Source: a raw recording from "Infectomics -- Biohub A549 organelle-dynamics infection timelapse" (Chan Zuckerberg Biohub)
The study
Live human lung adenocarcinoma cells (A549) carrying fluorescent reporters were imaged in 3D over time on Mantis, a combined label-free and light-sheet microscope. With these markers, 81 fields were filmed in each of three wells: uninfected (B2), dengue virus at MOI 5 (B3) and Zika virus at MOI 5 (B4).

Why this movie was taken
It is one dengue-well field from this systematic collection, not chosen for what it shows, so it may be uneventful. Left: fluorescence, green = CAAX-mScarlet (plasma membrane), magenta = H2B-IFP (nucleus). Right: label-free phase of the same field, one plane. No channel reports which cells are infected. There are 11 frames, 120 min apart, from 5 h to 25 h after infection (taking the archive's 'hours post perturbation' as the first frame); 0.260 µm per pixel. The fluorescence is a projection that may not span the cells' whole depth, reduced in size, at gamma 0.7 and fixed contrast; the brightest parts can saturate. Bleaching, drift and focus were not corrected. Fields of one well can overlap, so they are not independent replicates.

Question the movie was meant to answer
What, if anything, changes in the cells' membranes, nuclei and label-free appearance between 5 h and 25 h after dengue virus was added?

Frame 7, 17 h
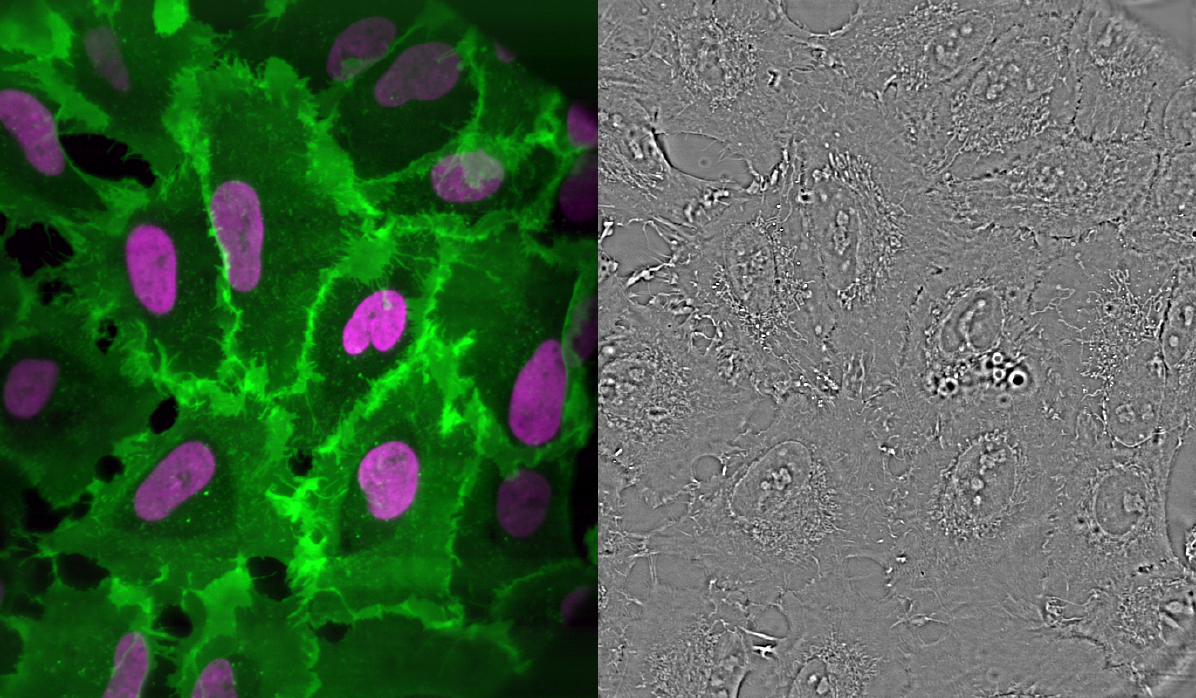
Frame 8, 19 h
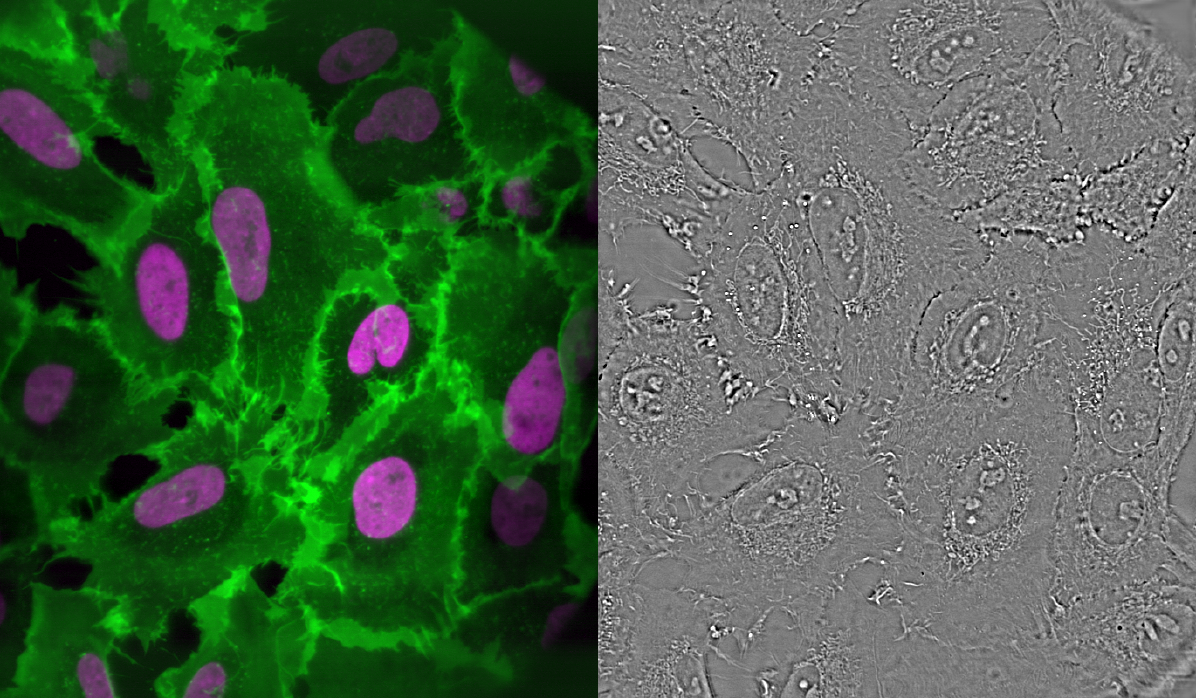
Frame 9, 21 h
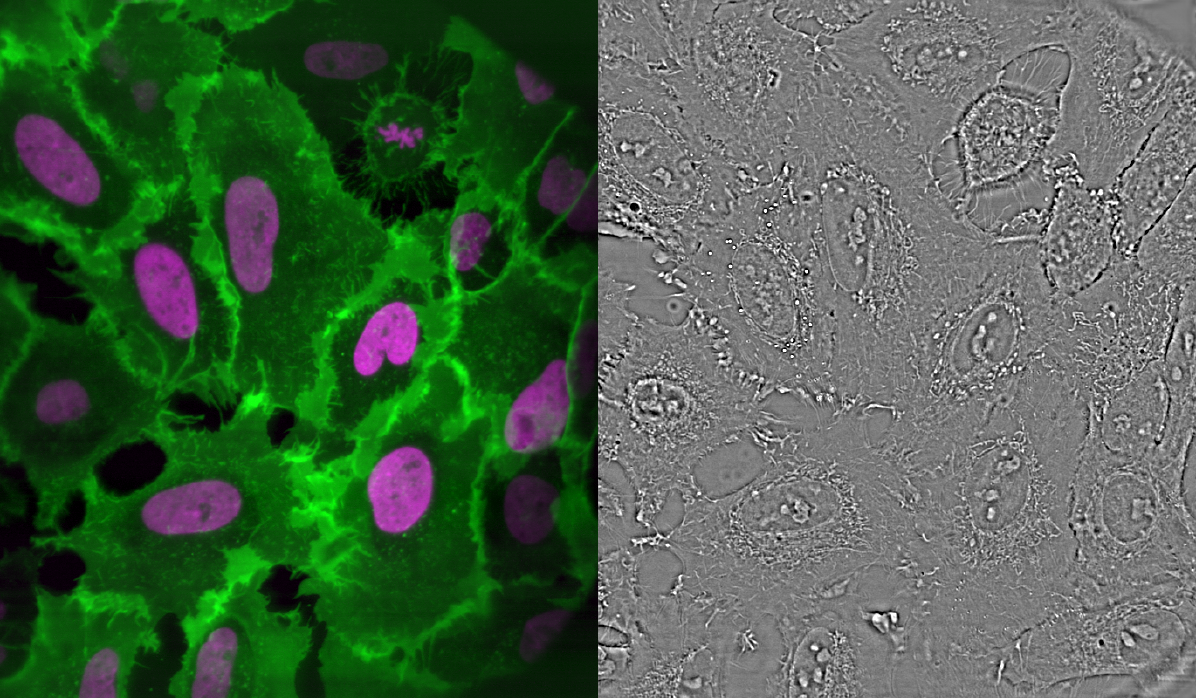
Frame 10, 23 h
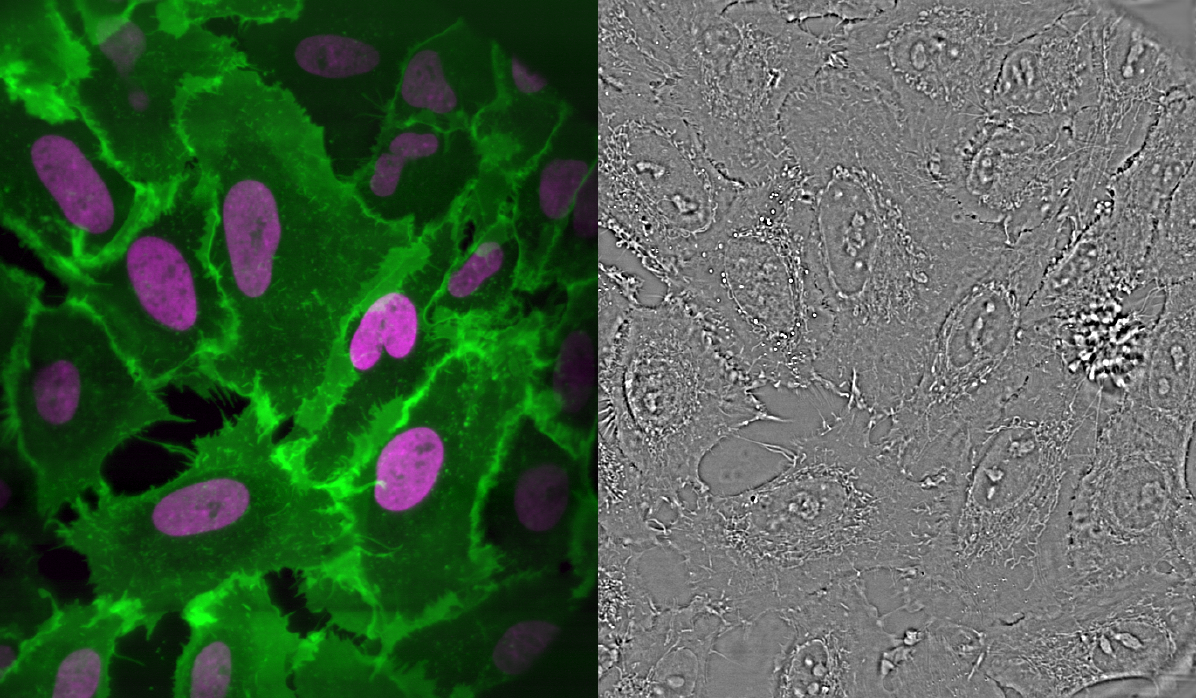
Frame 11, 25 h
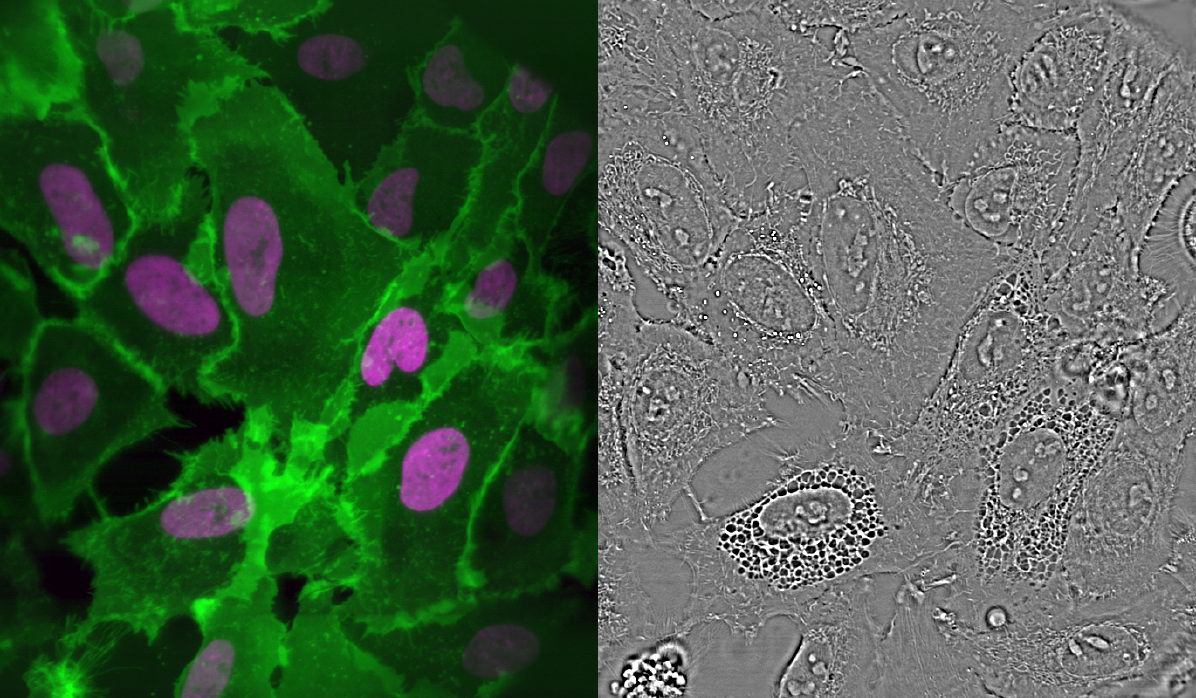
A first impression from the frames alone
Abrupt vacuolation of three adjoining cells while nuclei and spread shape persist. Seen: in phase, a honeycomb of rounded compartments fills the cytoplasm around the nuclei at 25 h, whereas these cells were only granular at 23 h. CAAX shows no matching rims, the nuclei stay whole and the cells stay spread. Known: membrane derived from the plasma membrane usually carries CAAX reporters into macropinosomes, so the missing rims weaken a macropinocytic origin such as methuosis. Inference: swollen ER or endolysosomes are likelier, either from late dengue infection or from another stress. The earlier notes report no such honeycomb in three uninfected fields and one Zika field at 25 h. This is still one cluster in one well, with no infection marker.

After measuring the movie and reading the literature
Three neighbouring dengue-well cells suddenly fill with vacuoles
In a well given dengue virus, three of about 18 lung cancer cells in one field filled with fluid-looking bubbles within one two-hour interval while staying spread with whole nuclei; this resembles what is described after Zika infection, but nothing here shows that these cells were infected or what the bubbles are.

What this movie cannot test comes first: whether the cells were infected, which compartment swelled, and what followed. There is no marker for the first two and the film ends at the event.

What is seen: between 23 and 25 h after dengue virus was added, 3 of about 18 A549 cells changed from finely granular cytoplasm to a honeycomb of dark compartments around the nucleus. Detected compartments rose from 4 to 56, 5 to 63 and 6 to 20; median diameter was 1.2-1.4 µm. Phase texture rose 86, 63 and 38 %, against 7 % in a non-vacuolated neighbour.

Could processing have made it? The phase panel is one plane of a reconstructed volume, so focus alters clarity. An overlapping field, 005004, shows the same cells granular at 23 h and vacuolated at 25 h; left-cell vacuoles match, with correlation rising from 0.13 to 0.47. For the right cell support is mixed: two patches rise to about 0.3 and one does not, and the pattern is less clear. An artefact is unlikely (about 3 %), but apparent severity may depend on the plane. This is one event seen twice, not a repeat.

Dark contents suggest water rather than lipid (inference). CAAX rims are not seen, but correlation with phase is marginally above the null in the left cell (0.081 against a maximum of 0.056) and within it in the right; the fluorescence is a projection that may miss this depth. A macropinocytic origin is weakened, not excluded. Nuclei are whole, although their area fell 2-8 % while two neighbours' grew.

Independent repeats number 0 of 2 other dengue fields, and none is seen in 1 uninfected or 1 Zika field. I viewed only their last four frames; the detector covered the rest, left one count of 13 in 008004 uninspected, and scored only 14 in the second view of the real case. Raw dark-spot counts do not separate fields. One event and one control field cannot link it to dengue; most cells in the field are unaffected.

I favour swollen ER (45 %) over endolysosomes (25 %) and mitochondria (20 %), and put dengue in these cells as the cause at about 35 %.

The record has no paper. Zika paraptosis-like vacuolation is known, and dengue-exposed blood monocytes vacuolate by 24 h. What may be new is only the filmed onset in epithelial cells of a dengue well. Blind scoring of all 243 fields, then organelle and dengue antigen staining, would decide.

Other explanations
Identity (with ER 45 %, these sum to 100 %):
1. Endolysosomal vacuoles, about 25 %. FOR: rounded, phase-dark, can lack CAAX. AGAINST: small, crowded, partly polygonal. Untested.
2. Swollen mitochondria, about 20 %. FOR: the honeycomb occupies the zone that held threads and granules at 23 h, and 1-2 µm is a possible size. AGAINST: nothing direct. Untested.
3. Methuosis or macropinocytosis, about 7 %. FOR: bright CAAX sheets and ruffles nearby; left-cell CAAX correlation slightly above its null. AGAINST: no rims by eye. The projection weakens this negative.
4. Focus or phase-reconstruction artefact, or lipid droplets, about 3 %. FOR: clarity differs between the two acquisitions, especially in the right cell. AGAINST: left-cell vacuoles match between them; nucleoli are sharp; neighbours look normal; contrast is opposite to droplets.
Cause: dengue in these cells about 35 %; local stress (dying or rounded neighbour, imaging light, osmotic or contact effects), spontaneous vacuolation or a bystander response about 65 %. FOR a local cause: three cells change in the same interval, with refractile debris beside two of them. AGAINST: the most affected cell is not next to the debris and a cell beside it is normal.

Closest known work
Nearest opened: PMC7508361 (passages read): Zika-infected human myoblasts, strong vacuolization at 48 h, caspase-independent, paraptosis-like. Same look; different virus and cell, later, fixed. Nearest for dengue, opened: PMC8121593 (passages read): 82.5 % vacuolated mononuclear cells against 24 % in mock at 24 h, linked to TNF-alpha; same virus and similar time, but blood phagocytes on stained smears.
PMC6971992 (passages read): review; time-lapse and EM showed ER-derived vacuoles in Zika-infected cells ending in paraptosis-like death.
PMC9555206 (passages read): says that earlier work used HeLa, foreskin fibroblasts and astrocytes; reports vacuoles in Zika-infected neural progenitors, more at 72 h.
PMC11546839 (passages read): says data on virus-induced paraptosis are limited.
PMC3366941 (opened): dengue rearranges and expands the ER early; no match for vacuol, dilat, honeycomb or A549.
PMC5470047 (Monel 2017, Zika massive vacuolization): tried, not in the open collection; known only through citing papers.
Abstract only: PMC1082913, huge vacuoles in dengue-exposed monocytes at 1-6 h; PMC6249643, label-free cytopathic effects of vaccinia, herpes and rhinovirus.
Left as possibly new: label-free capture of the onset, within 2 h, in epithelial cells of a dengue well. Not new: massive vacuolation in flavivirus-exposed cells.

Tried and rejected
Single-frame reconstruction fault: rejected for the left cell by the overlapping acquisition; for the right cell the support is by eye and by mixed correlations.
Lipid droplets: disfavoured by contrast.
CAAX-lined vacuoles: none by eye; correlation marginally above the null in the left cell, inside it in the right, so weakened, not rejected.
Nuclear condensation: not seen; area down 2-8 % while two neighbours grew.
Honeycomb candidates elsewhere: granular cells in the Zika field and 003006 contain bright bodies or scattered dark dots, not packed dark compartments.
Raw dark-spot count as a field-level measure: dropped, because 008004 scores 202 against 212 without a honeycomb.
Not done: 007003 could not be opened, limit reached; two further uninfected fields not opened; time or focus offset between the overlapping fields not determined; no tool calls remain for further tests.

